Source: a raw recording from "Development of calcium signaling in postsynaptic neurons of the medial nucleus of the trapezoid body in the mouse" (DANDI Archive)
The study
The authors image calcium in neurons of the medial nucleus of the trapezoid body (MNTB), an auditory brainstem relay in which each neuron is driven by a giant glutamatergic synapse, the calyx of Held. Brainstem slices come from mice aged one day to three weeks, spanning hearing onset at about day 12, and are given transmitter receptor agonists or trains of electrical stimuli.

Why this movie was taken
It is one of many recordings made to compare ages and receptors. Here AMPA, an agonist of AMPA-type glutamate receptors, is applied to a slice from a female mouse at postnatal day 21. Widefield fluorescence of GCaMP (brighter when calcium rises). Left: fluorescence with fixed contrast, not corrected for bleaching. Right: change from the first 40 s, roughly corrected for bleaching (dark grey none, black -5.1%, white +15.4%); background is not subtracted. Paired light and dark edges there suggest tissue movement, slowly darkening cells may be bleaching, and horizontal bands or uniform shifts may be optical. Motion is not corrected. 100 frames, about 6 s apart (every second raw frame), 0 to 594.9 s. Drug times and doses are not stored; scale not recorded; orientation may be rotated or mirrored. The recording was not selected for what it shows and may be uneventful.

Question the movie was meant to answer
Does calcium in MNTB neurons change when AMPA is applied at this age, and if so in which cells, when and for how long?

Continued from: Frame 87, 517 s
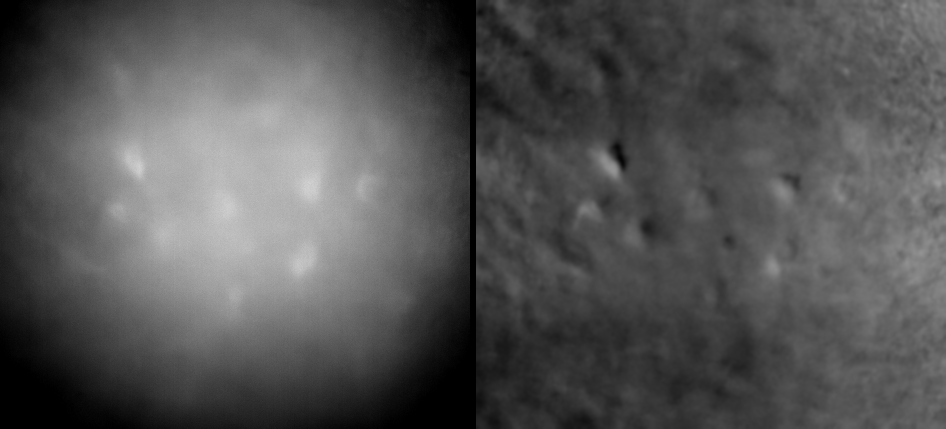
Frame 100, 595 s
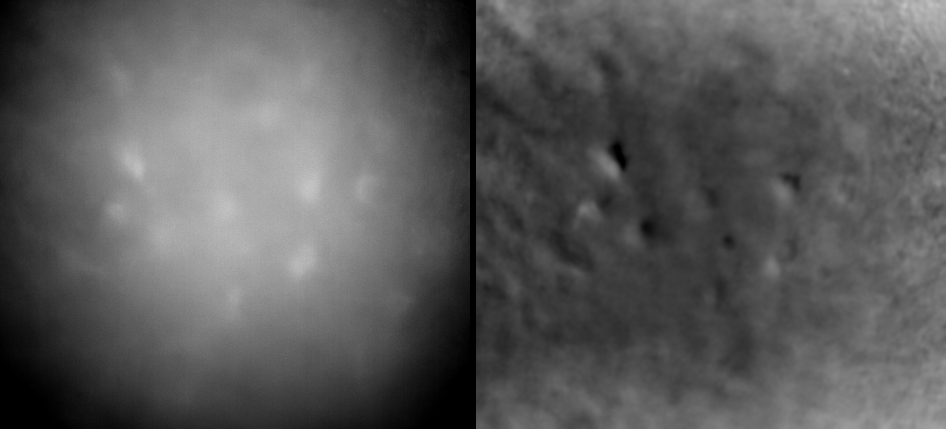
The MNTB neurons end the recording without another calcium rise from 517 to 595 s. The central cell's faint outline and the later responder's bright lower end persist, and responders and unresponsive neighbours dim together by about a tenth, so no cell is clearly losing calcium of its own. The margins lighten at 529 s, darken briefly at 535 s and are light again from 541 s while the middle slowly darkens, across cells and glow alike, which fits illumination with uncorrected bleaching.

At P21, then, three neurons raised calcium abruptly at about 144–156 s. The small side cell was nearly back to its earlier level by 240 s. The two stronger responders lost about 40% and a quarter of their gain within roughly 30 s of peaking and never returned fully to their earlier brightness relative to unresponsive neighbours, so their responses may have lasted minutes; focus drift makes this uncertain. Other visible cells showed no clear response. AMPA is the probable trigger, since other AMPA recordings of this study brighten at similar times, though spontaneous activity remains possible. Mature potassium currents, receptor desensitization and effective clearance could limit the load, but this movie cannot rank them.

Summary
MNTB principal neurons normally receive glutamate from a calyx of Held. AMPA receptors depolarize the cell, calcium can enter through voltage-gated channels or GluA2-poor AMPA receptors, and clearance restores rest. Bath AMPA tests the postsynaptic side without needing calyx release.

Through 138 s no visible neuron showed its own GCaMP rise; the abrupt 120 s brightening was a smooth ramp across the field, so illumination is the likelier cause. The central cell and a small side cell then rose between 138 and 144 s, by about 80% and nearly 30% of their signal above the surrounding glow. A third neuron began weakly at 144 s and became the strongest by 156 s, up about 70%. The diffuse glow rose about 3% with them and was back by about 204 s. The side cell nearly recovered by 240 s. The other two fell only partly by 186 s; the strongest then climbed slowly until about 250 s. Afterward responders and unresponsive cells dimmed together. No second abrupt rise followed through 595 s. The slice crept throughout, and some cells entered or left focus.

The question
The movie answers this partly. Calcium very probably rose in three neurons at 144–156 s, most clearly in two. The rise lasted about 100 s in the side cell. The two others stayed brighter than before, relative to unresponsive neighbours, until the end, so raised calcium may have lasted minutes, but focus drift or volume change could also sustain this. Most other visible cells showed no separable rise, though a small response could hide in out-of-focus glow or displacement edges. AMPA is the probable trigger: quiet cells and glow responded together, and four other AMPA recordings from this study brighten from about 145–190 s. Without the drug time, spontaneous activity remains possible. One slice cannot show how age shapes the response.

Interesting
Neighbouring neurons responded at slightly different times, and most not detectably. This could reflect AMPA access, receptor or potassium-channel differences, or cell health. I am fairly sure of the responses, but not of the cause of their differences. Repeated AMPA with cyclothiazide to block desensitization, then potassium-channel block and patch recording, could separate these.

The two larger responders did not return to their earlier relative brightness. Sustained AMPA current balanced by clearance, incomplete clearance, swelling or refocusing could explain it; confidence in any one is low, because some unresponsive cells also drifted in relative brightness. Confocal stacks with a calcium-insensitive marker, and AMPA-receptor block after the peak, would test them.

The diffuse glow rose and fell over about a minute alongside the somata. Neuropil, deeper neurons or, if they express GCaMP, glia probably contributed, with moderate confidence because illumination also shifts. Two-photon imaging with cell-specific GCaMP, a reference dye, tetrodotoxin and an AMPA-receptor blocker could identify the source.

